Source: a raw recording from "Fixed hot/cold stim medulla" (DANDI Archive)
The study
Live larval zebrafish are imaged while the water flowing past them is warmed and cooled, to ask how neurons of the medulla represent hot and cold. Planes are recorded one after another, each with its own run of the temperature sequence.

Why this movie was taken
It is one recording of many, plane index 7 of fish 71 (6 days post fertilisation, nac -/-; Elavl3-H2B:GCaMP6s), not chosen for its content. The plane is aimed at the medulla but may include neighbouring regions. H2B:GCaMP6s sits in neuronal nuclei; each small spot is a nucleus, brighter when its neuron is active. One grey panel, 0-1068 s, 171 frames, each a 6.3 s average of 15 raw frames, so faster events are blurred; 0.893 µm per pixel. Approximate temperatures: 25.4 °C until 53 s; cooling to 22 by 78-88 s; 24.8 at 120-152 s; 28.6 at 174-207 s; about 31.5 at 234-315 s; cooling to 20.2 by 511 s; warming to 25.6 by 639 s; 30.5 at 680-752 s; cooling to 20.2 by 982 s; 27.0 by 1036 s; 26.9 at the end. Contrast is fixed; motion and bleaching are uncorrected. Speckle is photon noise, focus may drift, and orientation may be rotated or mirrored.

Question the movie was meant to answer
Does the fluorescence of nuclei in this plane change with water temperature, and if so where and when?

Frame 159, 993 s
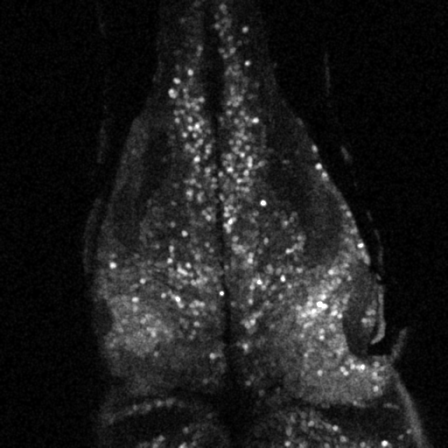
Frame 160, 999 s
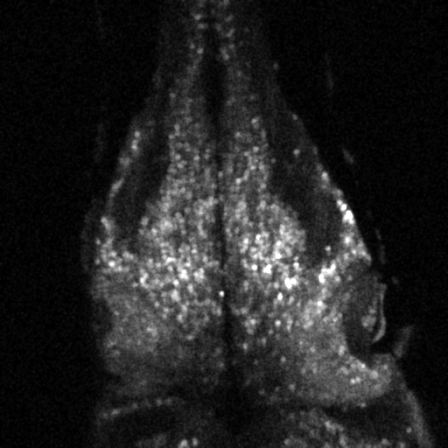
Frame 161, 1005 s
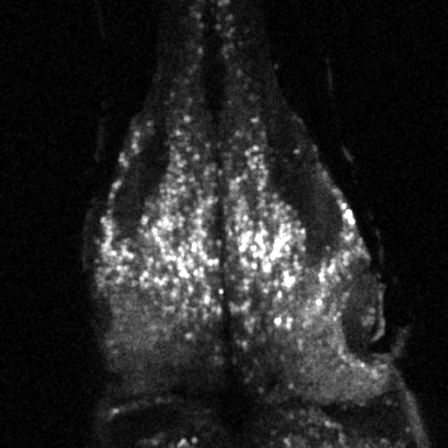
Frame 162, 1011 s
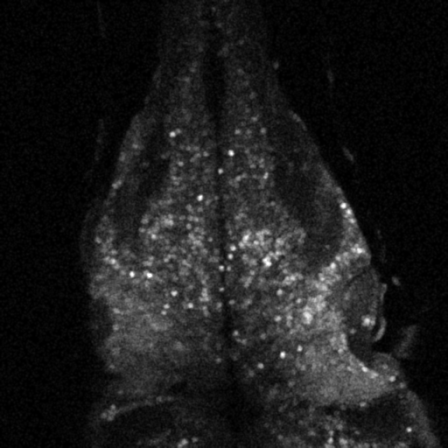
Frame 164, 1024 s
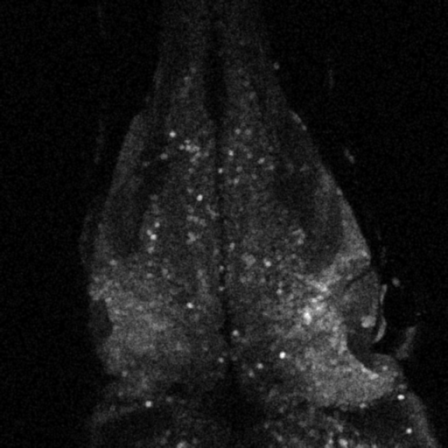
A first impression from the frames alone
A normally silent, dense medullary population fires once, for about 12 s. At 999-1005 s medullary nuclei fill territory that stays dim or sparse in every other sheet frame at either depth, then lose most of their signal by 1011 s. Arc flares, caudal bursts and cold activity do not recruit this dense field. The rostrolateral tissue stays diffuse and its individual cold-active nuclei are no longer prominent, so this is not general brightening. The cells may form a high-threshold pool used for struggling or escape, or the event may be a brief seizure-like or spreading depolarisation event. According to the notes, neighbouring planes show similar bursts at other temperatures, so fast warming is not required. Part of the change comes from the plane shift, but neither depth otherwise shows such a bright medulla.

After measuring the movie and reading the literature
Brief dense hindbrain burst recurs in one fish
In one young zebrafish, a dense field of cells on both sides of the lower hindbrain lit up together for about ten seconds, and similar bursts appear in two of three other recordings of that fish, during both warming and cooling; a struggle-like movement is a possible cause, but no behaviour was seen and a test for movement was inconclusive.

Two things remain undecided: whether the fish moved, and what started the burst. No behaviour was recorded in what I could open. Image smear in tissue outside the bursts, pooled over seven bursts, was not significantly raised (p = 0.14).

What is seen is firm. As the water warmed quickly from about 20 C, the medulla on both sides of the midline filled with bright nuclei for two 6.3 s frames, then returned near baseline in about 12 s. Of 271 regions chosen without reference to the burst, 167 lit up; no non-burst frame reached more than 124. Frames in the same position were dim. A small change of depth cannot be wholly excluded, and 15-frame averaging hides onset and order.

The reader's 'normally silent, fires once' is too strong. The same movie has a weaker burst at 465 s (154 of 271 regions), and only 30-40% of the burst nuclei stay below half peak elsewhere. The reader was right that ordinary arc flares do not recruit this field: overlap of arc and burst nuclei is close to offset controls (43% against 34%, 18% against 14%), although nuclei bright at 333 s overlap more (49% against 31%).

Two of three other planes of this fish show five further bursts. In plane 8, one burst during warming and another during cooling match at r = 0.92, above every other frame (at most 0.60). Pairs in plane 6 (0.63) and the main movie (0.57) match more loosely, and plane 8's weak third burst does not stand out. Plane 3 and two other fish show none, but they view other depths or fields. Every repeat therefore comes from one fish.

I favour a struggle or other strong movement, at about 50%. Bursts are abrupt, bilateral and short, with axial smear in the medulla in several, and powerful movements are known to recruit reserved hindbrain V2a cells (PMC6449084). Head-fixed larvae do struggle during such imaging (PMC12393609). Against it, smear outside the burst is absent in two of seven. The main rival is a response to temperature change in either direction: five of nine large steps in the three planes contain a burst, four do not. A seizure-like event is less likely, given the rostral limit, quick recovery and repeatable pattern, but caudal columns did brighten first in the main burst.

The source paper was not found. Left as new is only this: a dense, recurring medullary burst in one fish during slow temperature changes. It should be modelled separately before fitting temperature responses. A tail or motor-nerve record, with and without paralysis, would decide.

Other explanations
1) Thermal-change, arousal or autonomic burst without movement, about 28%. For: 5 of 7 bursts fall at three large temperature steps, and 5 of 9 plane-by-step cases (three planes; first warming, late cooling, late warming) contain a burst. Against: 4 of 9 do not, the responding step differs between planes, f75 and f93 fall in slow drift, and no burst occurs at the warmings to 28-32 C. My earlier statement that most such steps give none was wrong. 
2) Seizure-like event or spreading depolarisation, about 10%. For: dense, synchronous; caudal columns lead in the main burst; no voltage or movement record. Against: bounded rostrally, back to baseline in about 12 s, repeat pattern at r 0.92, and sparse activity back within 12 s in plane 6 (f23). Frames of 6.3 s cannot measure a spread. 
3) Strictly high-threshold pool silent except in escape or struggle, about 8%. Against: f75, and only 11% of plane 8 nuclei are silent outside the first burst, though later bursts count there. 
4) Focus or displacement artefact, about 4%. For: the tissue moves 3-5 px around the main burst, and axial displacement does not measure depth. Against: same-displacement frames are dim for all 6 bursts tested.

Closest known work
Nearest: PMC6449084 (opened at passages): in paralysed larvae, early-born hindbrain V2a neurons are recruited only in powerful escape or struggle-like episodes, late-born in spontaneous slow swims. Same: cells reserved for strong movement. Differs: one cell class, shock or touch, motor-nerve recording. Left as new: a dense burst during slow temperature changes in one fish, without behaviour. 
PMC12393609 (opened at passages): H2B-GCaMP6s two-photon with tail tracking; head-fixed larvae struggle, hindbrain motor-associated activity; no thermal stimulus. 
PMC12265949 (opened at passages): struggles precede passivity with persistent lateral medulla activity; ours ends in about 12 s. 
PMC6134141 (opened at passages): hindbrain swim map; struggles excluded. 
PMC6424556, PMC9139036 (not opened, search only): drug-induced seizures.

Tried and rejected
Displacement alone: rejected, 6 of 6 bursts. Bleaching or gain: rejected, background flat. The first pattern correlations used nuclei chosen on the burst and dF/F with a shared baseline; replaced by independently chosen regions. Near-zero pattern correlation did not by itself prove separate arc cells; replaced by direct overlap with offset controls. Movement from smear: not established (p = 0.14; main f160-161 ranks 34 and 56 of 171). 'Bursts also at steady temperature': rests on weak f93 only, and narrowed. Fish 72 cold activation at f62-70 is slow and graded, so not the same event. Averaging 15 raw frames cannot make a two-frame dense burst, but hides its onset, order and any rapid movement; single-plane optical sections could add or lose nuclei through depth shift. Post-burst quiet as passivity cannot be separated from normally quiet 24-26 C.

